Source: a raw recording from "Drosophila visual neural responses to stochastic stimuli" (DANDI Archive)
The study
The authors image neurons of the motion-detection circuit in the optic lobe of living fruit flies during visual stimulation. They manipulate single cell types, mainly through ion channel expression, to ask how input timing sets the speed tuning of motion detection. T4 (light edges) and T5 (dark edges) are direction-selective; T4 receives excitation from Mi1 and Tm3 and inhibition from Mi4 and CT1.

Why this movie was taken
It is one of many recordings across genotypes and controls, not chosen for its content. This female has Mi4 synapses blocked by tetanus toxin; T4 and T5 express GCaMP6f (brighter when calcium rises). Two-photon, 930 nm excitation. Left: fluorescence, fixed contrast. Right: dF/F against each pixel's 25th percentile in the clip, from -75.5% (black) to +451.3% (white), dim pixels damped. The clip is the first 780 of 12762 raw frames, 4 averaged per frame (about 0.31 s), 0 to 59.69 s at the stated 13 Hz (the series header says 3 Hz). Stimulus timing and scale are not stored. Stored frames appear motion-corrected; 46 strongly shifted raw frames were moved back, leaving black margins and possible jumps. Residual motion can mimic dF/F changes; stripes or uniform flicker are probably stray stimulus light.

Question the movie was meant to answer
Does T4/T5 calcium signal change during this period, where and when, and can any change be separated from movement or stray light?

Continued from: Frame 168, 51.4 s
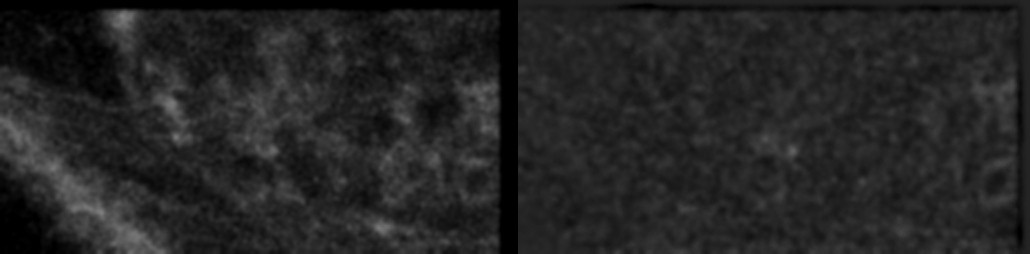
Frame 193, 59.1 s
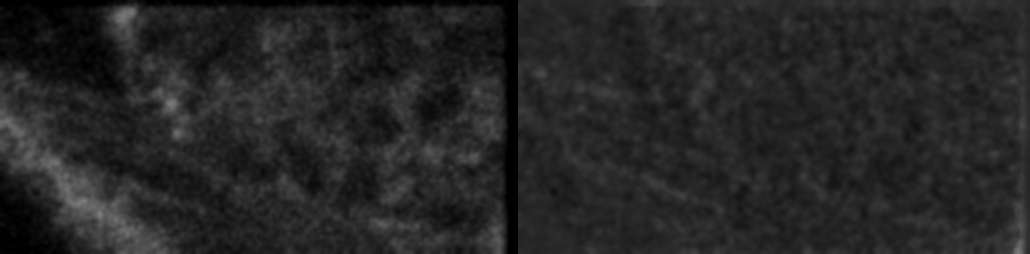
The T4/T5 arbors stay at rest through this interval, with no calcium bout like the earlier ones. The faint spot and the small loop near the far edge are both gone by 52.6 s, and the loop never became bright, in keeping with drift. At 54.2 s the strand narrows, different thin neurites come into view and paired edges cross the field, the strongest displacement of the interval, yet no arbor flares. Thin neurites beside the band and below the strand gain dF/F together again at 55.4 s, return to reference by 56.6 s and rise weakly by 59.1 s. Shared, reversible outlines with little gain in GCaMP6f fluorescence indicate small displacements or depth changes, and the brighter far border comes from the shifting margin.

Movement without bright arbors supports reading the earlier flares as mostly calcium. Activity has been local and brief, with no sustained rise across T4/T5. The background light in four companion recordings starts to rise only at about 58 to 59 s, so a further stimulus may not yet have reached this part of the visual field. Without stimulus times, the effect of blocking Mi4 remains unknown.

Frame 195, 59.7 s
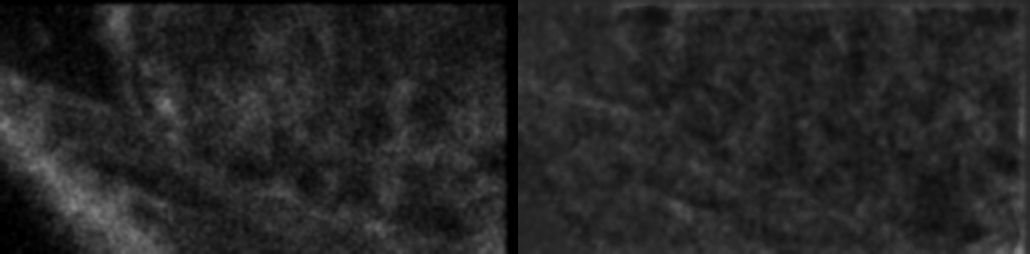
The T4/T5 neuropil has shifted, probably in depth as well as sideways, and still shows no clear calcium bout as the clip ends. At 59.4 s the patchy strand narrows and changes form, different thin neurites come into view below it, and weak paired raised and lowered edges appear across the field, much as at 54.2 s. A faint fork near the far edge rises slightly in dF/F, then partly fades and changes shape by 59.7 s. It is far weaker than the earlier flares and arrives with the displacement, so focus is the simpler explanation, although a small local calcium rise is possible.

Background light is rising again in the companion recordings by about 59 s, as it did shortly before the first bout, so a fifth sweep may be about to start; the clip ends too soon to see it, and its absence says nothing about habituation or loss of response. The earlier sweeps remain probable T4/T5 calcium signals driven by moving edges, with small focal changes added in places. What Mi4 silencing changes in them stays untested.

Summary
T4 and T5 compute the direction of moving light and dark edges from inputs offset in visual space. In this fly, tetanus toxin should remove Mi4 inhibition from T4. GCaMP6f shows mostly quiet neuropil, crossed by four brief waves that are probably calcium rises passing from arbor to neighbouring arbor. After early displacement and one ambiguous brightening of the strand tip near 0.6 to 0.9 s, two waves ran outward from the strand tip to the far edge (10.8 to 13.2 s and 23.4 to 25.8 s), and two ran inward from the far edge to the strand tip (34.2 to 36.3 s and 46.8 to 48.6 s). Each advanced at about 0.3 field widths per second. In the first and third, the brightest part of the broad band travelled in step with the arbors; in the second it brightened without travelling, and in the fourth it stayed dark. Fluorescence fell within a second after most waves, consistent with calcium clearance once input stopped; one process lingered to about 27.4 s. The rest of the clip showed displacement but no clear bout.

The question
Yes for where and when: T4/T5 calcium probably rises locally in four sweeps. Orderly advance in both directions at similar speeds, swellings fading in place (25.2 to 26.2 s) and a fixed fork brightening (34.5 to 34.8 s) argue against movement and stray light. The strand kept its resting texture during much of the first, third and fourth sweeps, and displacement at 28.6, 41.2 and 54.2 s produced no flares. Depth change probably contributed during the second sweep and around 36 s. The large image jump at 11.4 to 12.0 s left the underlying structures in place once undone, so it may be a registration error. Four of five other flies, including controls, show activity near all or most of the same times, with background light rising near 12 and 34 s and falling near 24 and 47 s. The sweeps are therefore probably responses to light and dark edges moving one way and then the other. Stimulus records are not stored, so tuning and the effect of Mi4 block cannot be judged.

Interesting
1. The sweeps may separate T4 from T5. Those with rising background light (first and third) carry a travelling signal in the band; those with falling light do not. The band could be the T4 dendrite layer in the medulla, which dark edges would not activate. Confidence is moderate for the edge polarity, low for the cell assignment because focus also changed in the second sweep. Test: label T4 and T5 separately and repeat light and dark edges.

2. Outward and inward sweeps light differently shaped processes at similar places, for example at the strand tip at 11.1 and 36.0 s. These could be T4/T5 subtypes with opposite preferred directions. Confidence is low, since small depth shifts also change the shapes. Test: sweep edges in both directions repeatedly, with a red structural marker to track depth.

3. T4/T5 cells still respond in sequence with Mi4 silenced, at about the same times as in control flies. If the light-edge sweeps are T4, Mi4 output is not required for T4 to respond; whether it sharpens direction or speed tuning is unknown. Confidence is moderate for the response, none for tuning. Test: compare opposite directions in single T4 cells with and without Mi4 block, across several speeds.

